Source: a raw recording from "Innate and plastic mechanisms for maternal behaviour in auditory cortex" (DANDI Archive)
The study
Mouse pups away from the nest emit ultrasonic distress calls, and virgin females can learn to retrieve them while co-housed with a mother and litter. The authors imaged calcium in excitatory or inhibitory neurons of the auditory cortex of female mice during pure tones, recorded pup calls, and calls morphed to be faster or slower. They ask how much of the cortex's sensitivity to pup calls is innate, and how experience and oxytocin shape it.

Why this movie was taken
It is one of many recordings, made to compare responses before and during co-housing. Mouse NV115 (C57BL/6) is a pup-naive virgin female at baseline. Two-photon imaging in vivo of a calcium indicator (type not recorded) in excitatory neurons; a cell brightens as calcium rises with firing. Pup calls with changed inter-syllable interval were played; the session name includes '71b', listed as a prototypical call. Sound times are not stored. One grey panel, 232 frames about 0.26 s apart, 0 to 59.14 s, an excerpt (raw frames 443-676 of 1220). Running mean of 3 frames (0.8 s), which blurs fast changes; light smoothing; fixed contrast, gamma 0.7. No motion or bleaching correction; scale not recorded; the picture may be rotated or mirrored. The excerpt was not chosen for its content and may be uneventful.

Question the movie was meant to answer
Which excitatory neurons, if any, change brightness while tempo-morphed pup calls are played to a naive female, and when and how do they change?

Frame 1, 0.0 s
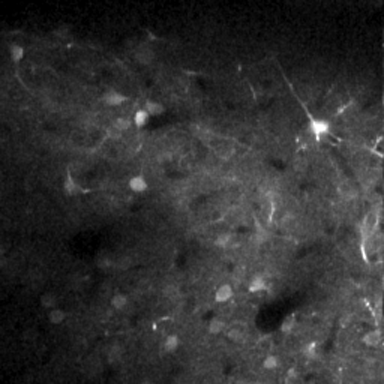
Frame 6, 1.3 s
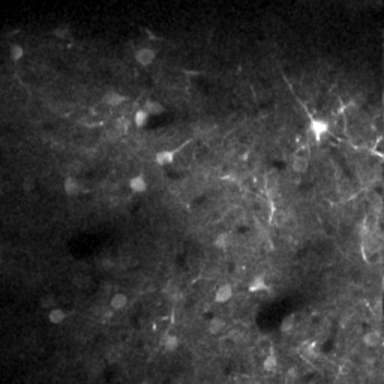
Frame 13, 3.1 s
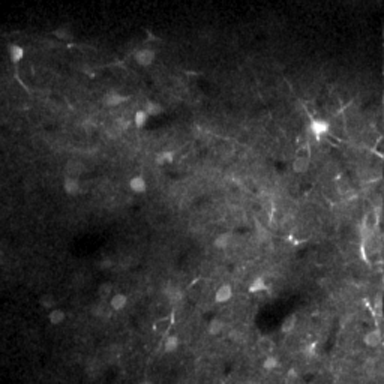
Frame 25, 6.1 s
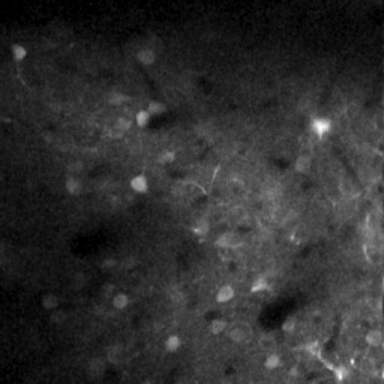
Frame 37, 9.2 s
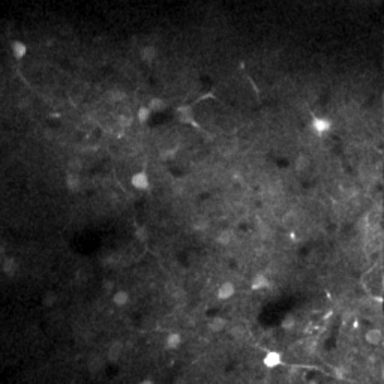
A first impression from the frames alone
The same bright neuron shows two different sets of lit branches in different events. Frames: near 1 s and 45 s the neuron lights with its oblique dendrite, many short branches and a piece at the right edge. Near 58 s it lights with the oblique dendrite and a long, roughly vertical neurite, without the lower fan. The event near 33 s starts with star-like branches and the edge piece (33.0 s) and by 33.8 s shows the long vertical neurite instead. Established: calcium in cortical dendrites can be branch-specific. Inference: different inputs may recruit different branches of one cell, or distinct partner cells may join each event. A small depth shift could also swap thin branches.

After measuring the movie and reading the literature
Fibres around one neuron keep different time
Two sets of thin fibres light up around one bright mouse auditory-cortex neuron; one set keeps its own time and probably belongs to another cell, while the ownership of the other set cannot be decided from these images.

A bright neuron brightens four times in this minute, and different fibres light around it in different episodes. That is seen. Set E (edge piece, left fan, NE piece) is strong in 3 of 4 events; set V (vertical neurite, side branch, second oblique) in 2 of 4. The unsaturated stub rises 0.44, 0.32, 0.36 and 0.33, so stub amplitude does not explain the choice. Who owns the fibres is untested: no z-stack exists.

E probably belongs to another cell. Only 2 of 6 E peaks coincide with a stub peak, against 4 of 4 for the attached oblique trunk and 3 of 4 for the basal stalk. With the stub nearly silent, E is on in 12 frames and the attached processes in none. E follows a neurite 95 px away even after removing the stub (partial r 0.83-0.89 for edge and fan), and attached processes do the opposite. In the other same-field baseline movie, 705, the E pieces light together in 2 of 2 episodes without a sharp soma in view, and the distant neurite follows (r 0.87). Against this, E also tracks a defocused patch at the soma position in 705 (r 0.70; 99th percentile of random sites 0.55), and the NE piece keeps a partial link to the stub (0.42). The patch may be a second soma above or below, or the same one at another depth.

V is undecided. All 3 V peaks coincide with stub peaks, and V is never strong with the stub low, as an own branch would be. But two of those peaks are strong and one is doubtful; the timing test was chosen afterwards; no junction is visible; and a spot 234 px away follows V too.

Could processing make this? A single plane overlays crossing processes, which is my account of E. The 3-frame mean blurs order, so the E-before-V sequence at 33 s is not relied on. Clipping hides true somatic peaks. The excerpt is 234 of 1220 raw frames, so recurrence is counted on four events only. Drift or focus alone fails, since both sets are lit in the same frames, and neither follows the depth-like index consistently.

Branch-specific calcium is known in traced or patched cells (PMC6821494, PMC8979587); nothing beyond an untraced example is left as new. The source paper could not be opened. Sound times are missing, so no link to pup calls is claimed.

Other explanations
Both sets are branches of this one neuron (about 7%). For: the ring of E pieces and the 705 patch; V's timing with the soma. Against: points 1-5 above for E.

V alone is this neuron's branch, with variable recruitment (about 25%). For and against as listed under V. Another cell or axon co-active with the soma is at least as good an account. Untested without a stack.

Axial or lateral shift as the main cause (under 5%). For: a depth-like index correlates about -0.7 with S and E, though activity contaminates it. Against: both sets are lit in the same frames 131-134; V on at index -0.17 and -0.01 but off at -0.21; E on at -0.21, 0.00 and +0.28 but off at -0.01; static structure r 0.86-0.88 between event 2b, 3 and 4. A small shift could still change thin-branch amplitude.

Scaling with somatic amplitude: rejected in the stub. Events 2 and 4 match within 2% while edge differs 2.3x and fan_l 6x. True somatic peaks are clipped, so equality at the soma itself is untested.

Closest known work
Nearest opened: PMC6821494 (passages), soma plus traced dendrites in mouse motor cortex with 3D registration; most dendritic transients coincide with global events, isolated branch events are rare, amplitude may vary by branch. Same: whether branches light separately from the soma. Differs: branches were traced there, not here. Left as new: nothing established; only an untraced example in auditory cortex.

PMC8979587 (passages): some L2/3 branches lack spike-evoked calcium without local synaptic input while sister branches have it. Same: could explain V. Differs: identified branches, patch recording and uncaging.

PMC9233502 (passages): L2/3 tuft and basal dendrites in mouse auditory cortex, assigned by sparse labelling and z-stacks, which this movie lacks.

PMC5535952 (abstract only): in dense labelling, signals from processes cannot be allocated to individual neurons; closest to my account of E.

PMC6974354 (abstract only): high, asymmetric soma-tuft coupling in V1 layer 5.

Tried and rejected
First soma ROI and saturation count misplaced, redone in a check. Locating a second soma in main from increments failed because of saturation and falling baselines. Deconvolved soma versus E in quiet frames was weak (0.20 or less core, 0.30 rim), inconclusive. 705 frame 63 looked like V without the soma; the overlay shows another fibre, so it is not used. A lagged (FIR) prediction from the stub did no better than the instantaneous one for E. At a looser threshold (stub below 25%, ROI above 20%) attached processes also pass, 11 and 5 frames against E's 42, so the 15%/30% cut is the one quoted. In 711 two processes beside one soma lit in 4 of 4 peaks.

